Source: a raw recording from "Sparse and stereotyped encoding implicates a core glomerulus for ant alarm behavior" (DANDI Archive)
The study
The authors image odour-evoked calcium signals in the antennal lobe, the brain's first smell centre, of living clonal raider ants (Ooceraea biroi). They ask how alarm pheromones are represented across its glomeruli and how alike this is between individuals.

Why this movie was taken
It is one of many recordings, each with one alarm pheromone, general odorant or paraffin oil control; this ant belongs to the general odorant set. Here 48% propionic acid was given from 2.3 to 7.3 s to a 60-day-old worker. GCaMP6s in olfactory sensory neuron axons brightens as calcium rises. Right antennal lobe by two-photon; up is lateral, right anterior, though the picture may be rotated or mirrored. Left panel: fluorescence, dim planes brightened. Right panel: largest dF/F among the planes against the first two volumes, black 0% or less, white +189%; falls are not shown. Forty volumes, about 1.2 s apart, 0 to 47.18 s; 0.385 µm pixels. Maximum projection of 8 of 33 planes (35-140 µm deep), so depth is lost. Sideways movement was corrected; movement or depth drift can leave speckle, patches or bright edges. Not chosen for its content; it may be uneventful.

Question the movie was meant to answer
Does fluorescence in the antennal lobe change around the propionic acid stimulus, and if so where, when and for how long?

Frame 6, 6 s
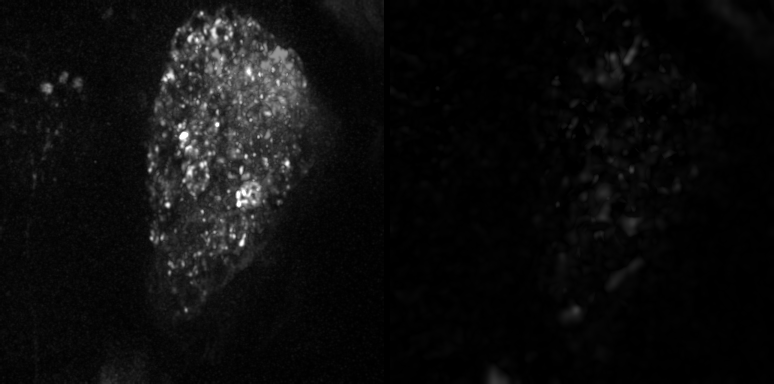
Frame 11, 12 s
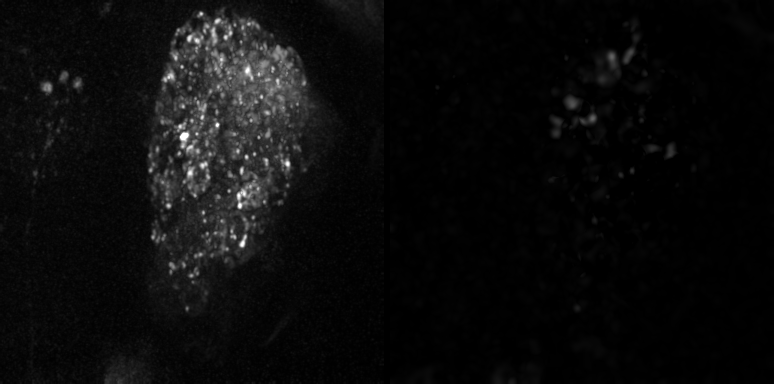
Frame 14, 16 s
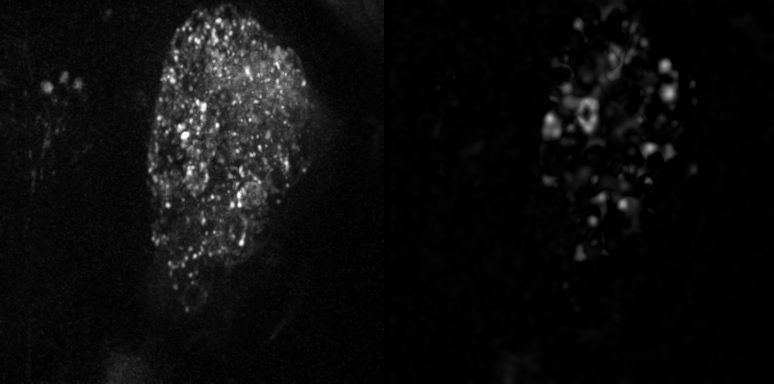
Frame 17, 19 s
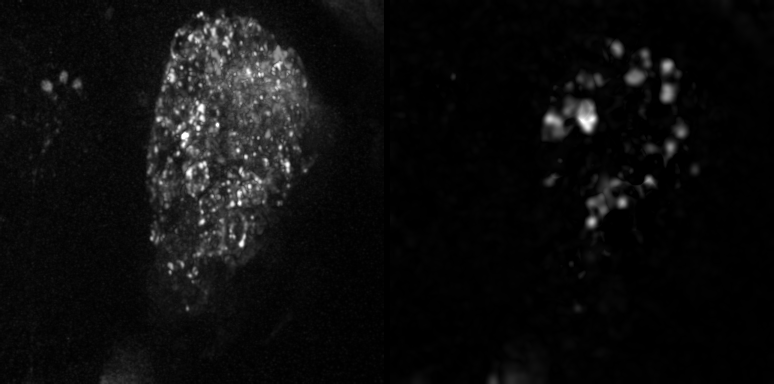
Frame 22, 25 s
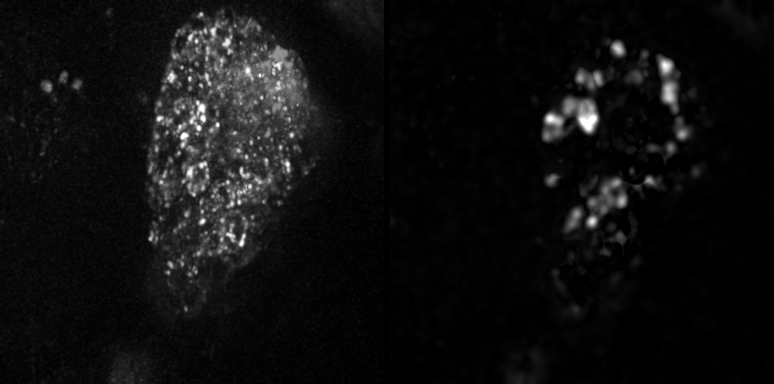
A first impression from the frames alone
Reversible lobe-wide loss of fluorescence beginning near the end of the odour pulse. Seen: the notes measured a fall from about 7 s to roughly 13% below the start at 13 s, with recovery by about 21 s. It affected all quarters of the lobe, the grain pattern was at first little changed, and spots outside did not dim. Known: some odours silence basal firing of fly sensory neurons, and GCaMP fluorescence falls at low pH. Inference: propionic acid may lower resting calcium across many sensory axons, or acid may quench the indicator. A depth shift is a strong rival because grains changed from about 12 s. The change map hides falls, so this could be missed in routine analysis.

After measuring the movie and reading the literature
Ant smell centre dims around an acid puff
In one recording of one ant, the whole smell centre dimmed by about 12% around the end of a propionic acid puff and then recovered; the dimming of the tissue is real, but a second acid trial in the same ant did not clearly repeat it and similar slower dimming occurred without acid, so what caused it is unknown.

Resting GCaMP6s fluorescence in ant olfactory axons could fall if an odour suppressed spontaneous firing. The first reader saw a fall around a propionic acid puff and offered this, or acid quenching, as cause. The fall is real in this movie. Its cause was not testable with what was available, and the one same-ant repeat speaks against a reliable acid effect.

Seen. The lobe mean is flat to 6 s, falls to -12% by 12-13 s and is back at 20.6 s. Of 103 grains, 63 could be followed through every volume from 3.6 to 13.3 s, and 94% of these dimmed. Looking backward from the dim volumes gives the same loss as looking forward. Fine contrast falls less than the mean, and equally poor grain matching just before the fall came without dimming, so gross loss of focus is not the cause. Three spots outside the lobe do not dim, though they brighten slightly and drift in other movies. Recovery is slower in matched grains (23-29 s) than in the mean, which new bright spots lift.

Against an acid effect. In this ant's second acid trial the change is -3.0%, less than ethanol's -5.0% and far from -11.4% here; it was already under way by 3.6-4.8 s. Ethanol grains end 18-20% down and oil grains are 10% down at 29 s. In ants 2 and 3 the mean drops 14% with similar timing, but the tissue moved and 8 of 100 and 0 of 93 grains could be followed. Thus the fast, reversible, trackable fall is seen in 1 of 4 acid movies. Timing alone, steepest near 5 s in 3 of 4, favours a stimulus link, but movement could share that timing.

Could processing create it? Lateral correction and fixed contrast cannot. A maximum projection of 8 of 33 planes keeps the brightest plane at each pixel, so a 1-2 um depth or tilt change could still dim grains somewhat while keeping the pattern. The grain tests make this less likely at 7-13 s; after 13 s the pattern does change.

Nearest known: the same group reports a very small negative propionic acid deflection in two glomeruli of this line (PMC11265976). Falls are also known in fly sensory axons and in projection neurons of another ant. What remains new is a lobe-wide extent, in one trial. The source paper could not be read.

Needed: 3D registration of all planes, signed change per glomerulus, and every acid, ethanol and oil trial of each ant.

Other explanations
1. Motion, tilt or small depth shift around the stimulus: about 30% as main cause. For: movement at about 6 s in ants 2, 3 and oil; pattern change after 12 s here; outside spots brighten 2-14%. Against, in this movie: forward and backward matching agree, contrast is not lost more than mean, and equally poor matches at 4.8 s came without dimming. A 1-2 um shift is not excluded.
2. Slow scanning-related decline or bleaching: about 30% as main cause. For: ethanol -18 to -20%, oil -10%, second acid trial -5 to -11% in matched grains. Against: here it is faster, starts at 6-7 s, and matched grains end at +2%.
3. Acid quenching of GCaMP: about 5%. Odour passed over the antennae while brain axons were imaged; acid reaching the brain in seconds seems implausible (inference). Untested: no pH-insensitive marker.
4. Laser or detector dip: about 3%. Spots do not dim.
5. Display or lateral registration: about 2%. Fixed contrast, 0.3% saturated lobe pixels, median shift 0 px.

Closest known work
Nearest: PMC11265976 (opened): same ant line and indicator, 48% propionic acid, 15-20 and 60-61 day ants. Same: negative deflection to propionic acid. Differs: very small, in two of six focal glomeruli (G2, G3), in young ants and smaller with age; not lobe-wide. Left as new: extent over the whole lobe and size near 12%, in one trial.
PMC5676773 (opened): fly odours that suppress basal OSN firing lower GCaMP6m signal in glomeruli. Same sign and cell type; differs in flies with single OSN types restored.
PMC2841603 (opened): in the ant Camponotus fellah 12% of responses were calcium decreases, slower than excitation, minimum as late as 1 s after offset. Differs: projection neurons, dye, aldehydes, ketones and alcohols, single glomeruli.
PMC6957311 (not opened, abstract): odour-evoked inhibitory maps in fly with a chloride sensor.

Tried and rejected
Gross loss of focus as sole cause at 7-13 s: not supported. Cross-trial pattern matching for a depth offset: correlations 0.33-0.52, uninformative. Fall map as the later rise map: r=0.07. Faint objects beside the lobe as controls: too noisy or moving, and several dim. Outside spots as a stable reference in the other two same-ant movies: they dim to about -29% (ethanol) and -51% (second acid trial, late), so they are imperfect controls. Hinge fit of onset: 3.6 s with residual sd 2%, not relied on. Late bright spots repeat poorly between the two acid trials (right-panel r=0.19).

